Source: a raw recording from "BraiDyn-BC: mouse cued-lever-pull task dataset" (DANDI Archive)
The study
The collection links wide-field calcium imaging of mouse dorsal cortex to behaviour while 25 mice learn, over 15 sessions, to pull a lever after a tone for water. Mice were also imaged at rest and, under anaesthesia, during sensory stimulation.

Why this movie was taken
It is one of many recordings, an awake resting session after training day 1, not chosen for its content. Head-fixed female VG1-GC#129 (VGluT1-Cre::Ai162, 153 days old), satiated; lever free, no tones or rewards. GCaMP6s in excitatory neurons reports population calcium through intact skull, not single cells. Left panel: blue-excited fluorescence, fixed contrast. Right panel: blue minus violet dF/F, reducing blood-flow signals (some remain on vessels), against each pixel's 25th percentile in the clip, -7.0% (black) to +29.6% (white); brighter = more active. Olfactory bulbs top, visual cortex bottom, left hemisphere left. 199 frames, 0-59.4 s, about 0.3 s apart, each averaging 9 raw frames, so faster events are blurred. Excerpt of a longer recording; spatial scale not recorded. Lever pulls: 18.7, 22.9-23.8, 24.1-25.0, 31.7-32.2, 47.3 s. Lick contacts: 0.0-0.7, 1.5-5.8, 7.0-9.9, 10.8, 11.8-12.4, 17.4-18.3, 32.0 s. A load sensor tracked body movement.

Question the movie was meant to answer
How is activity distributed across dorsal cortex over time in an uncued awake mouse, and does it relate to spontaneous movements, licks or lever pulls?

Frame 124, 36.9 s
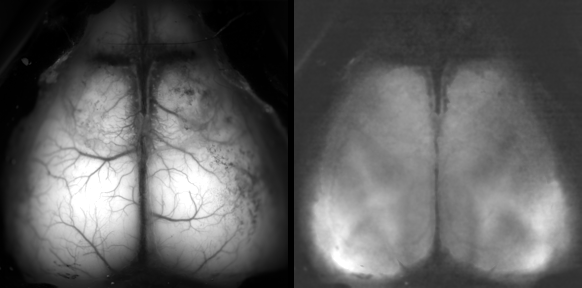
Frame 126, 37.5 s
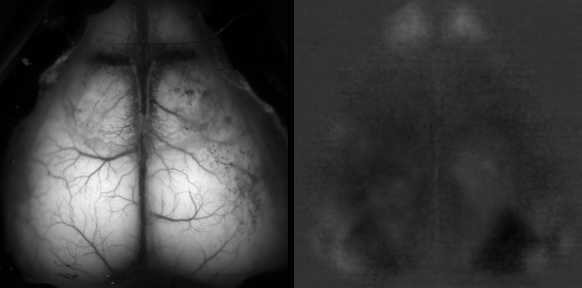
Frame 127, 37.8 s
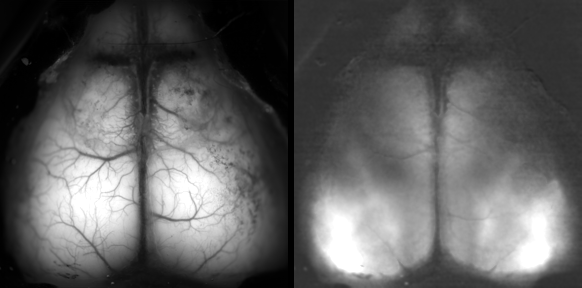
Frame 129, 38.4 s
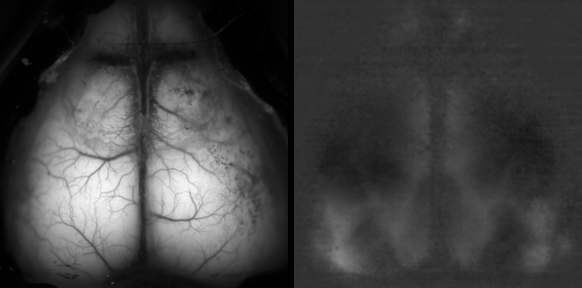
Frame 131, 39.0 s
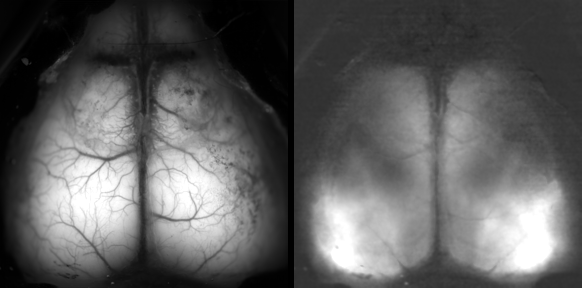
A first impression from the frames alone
One-frame cortex-wide bursts separated by deep troughs appear once the mouse is nearly still. Seen: from 35.1 s calcium jumps within about 0.3 s across both hemispheres at 35.1, 36.9, 37.8, 39.0, 42.3, 49.8, 52.5 and 54.9 s, without recorded licks or pulls. Blue fluorescence also brightens, while the bulbs and the field outside the brain do not follow, so a lamp flicker is unlikely. From the data: movement averages 0.2-0.6 of the session mean around the bursts. The first four grow (35.1 weak, 36.9 stronger, 37.8 and 39.0 saturating the display over posterolateral cortex) and then the spacing lengthens. Known: quiet or drowsy cortex shows up-state-like waves, and some GCaMP6 lines have brief epileptiform events, usually frontal-lateral. Inference: a low-arousal population rhythm is likelier, but the growing run and posterior peak fit neither explanation cleanly.

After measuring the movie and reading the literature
Cortex-wide flashes in a resting mouse
In a one-minute clip of a resting mouse, both halves of the cortex repeatedly flashed with activity for about half a second and then went quiet; similar flashes appeared in clips of two other resting mice but almost never in three lever-task clips, which fits a known quiet-rest or drowsy brain rhythm, though the cause was not tested.

Not tested, and needed for any claim of cause: field potentials, pupil or face video, and the raw 30 Hz frames. The movement association is also not significant (p=0.07).

What is seen is solid. In the first 34 s of this resting clip, cortical activity comes mainly in slow swells. From 35.1 s it comes in bilateral flashes followed by quiet. All eight named flashes are real: the mean signal rises 8-15 % in one 0.3 s step, against a typical step SD of 1.8, over 80-99 % of cortical pixels. They last about half a second, so they are not single-frame events. Violet fluorescence, recovered by subtraction, changes by under 1 % and the bulbs do not follow, so blood flow and lamp flicker are unlikely. Dim background does brighten in blue, so the first reader's 'outside the brain' argument is weak.

The boldest claim kept is about occurrence. Sharp events number 33 in three resting clips (12, 13, 8) and 1 in three task clips. Matched for low movement, they are 22 in 89.4 s of rest and 0 in 50.4 s of task, and the contrast holds at every threshold tried. A step-only criterion does find one low-movement jump in a task clip. This covers three mice, one minute each; it does not establish a rule for the line.

Three parts of the original account weaken. Unclipped posterolateral peaks are 11.7, 19.0, 22.8 and 21.3 %, so the growing run is slight. The mouse was already still at 26.4-31.5 s without bursts. In mouse 78, large jumps are commoner during movement, and 4 of 8 sharp events lie near pulls.

Could processing have made it? Nine-frame averaging cannot create an 8-15 % bilateral jump, but it blurs width and order, so '0.5 s' is an upper-end estimate and no origin can be named (inference). The 25th-percentile baseline sets where zero lies, so 'deep trough' is relative, and clipping distorts peaks and troughs. Blue intensity, free of the subtraction, shows the same events. Excerpting limits any statement about how often such epochs occur.

The best reading, inferred at about 0.72, is a slow-wave-like state of quiet rest or drowsiness. The nearest paper opened, PMC9722264, describes such bursts alternating with silence, stated to occur in awake rest; head-fixed mice often sleep. Epileptiform activity is the main rival, disfavoured by its usual antero-lateral focus and by the authors' own check, but not excluded. What remains new is a documented example only.

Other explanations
1. Epileptiform (interictal-like) events of GCaMP lines, about 0.15. For: brief, large, bilateral, five maps alike at r 0.92-0.98, ~1 s minimum spacing, and a narrow high-prominence posterior group in this clip and mouse 116; 1/5 Slc17a7-Cre;Camk2a-tTA;Ai93 mice had such events. Against: published events are largest antero-laterally and typically absent or smaller in visual cortex; size and map vary here; the dataset authors report no such signs. The deciding test (width <200 ms, or LFP) cannot be run at 0.3 s per frame. Absence in task does not by itself exclude it.
2. Unrecorded whisking, face or eye movement, or light change, about 0.10. For: visual areas dominate in this mouse; mouse 78 events partly sit near pulls. Against: nearly whole-cortex onset within one frame, with undershoot. Not testable without the face video.
3. Lamp, motion or haemodynamic artefact, about 0.03. Against: flat violet, unresponsive bulbs, area-specific maps.

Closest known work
Nearest: PMC9722264 (passages opened): slow-wave-like bursts alternating with silence, stated to occur also in awake rest, imaged wide-field partly in Emx1-Cre;Ai162. Same: form of activity and reporter. Differs: its slow waves were mainly under isoflurane, ~0.1 Hz. What is left as new: only the example, i.e. posterior-heavy bursts at rest in VGluT1-Cre::Ai162 and their near-absence in task clips.
PMC5604087 (opened): GCaMP6 epileptiform events. Same: brief, >10 % dF/F, bilateral. Differs: antero-lateral focus, other genotypes (Ai162 not listed).
PMC5401891 (passages): global wave events in voltage imaging; visual-to-motor motif rises toward awakening. Differs: emergence from anaesthesia.
PMC7758068 (passages): head-fixed mice frequently sleep, raised delta. Differs: blood volume and LFP, no calcium maps.
PMC5648115 (passages): delta-band transcranial GCaMP6 connectivity. Differs: averages, not single events.
PMC5550430 (passages): interictal events in visual cortex. Differs: picrotoxin-induced.

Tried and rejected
Lamp flicker: rejected on the bulbs, not on dim background, which does brighten in blue. Haemodynamics: rejected, small violet change. Duplicate frames: none. Pull-locked events: 0 of 12 here. A movement rule common to all mice: not found. Growing run as a separate phenomenon: not supported. Rest-task contrast as a threshold effect: rejected over seven thresholds. Propagation or first-active area: not resolvable at 0.3 s. Searches for Ai162 epileptiform reports found none; that is not proof of absence.

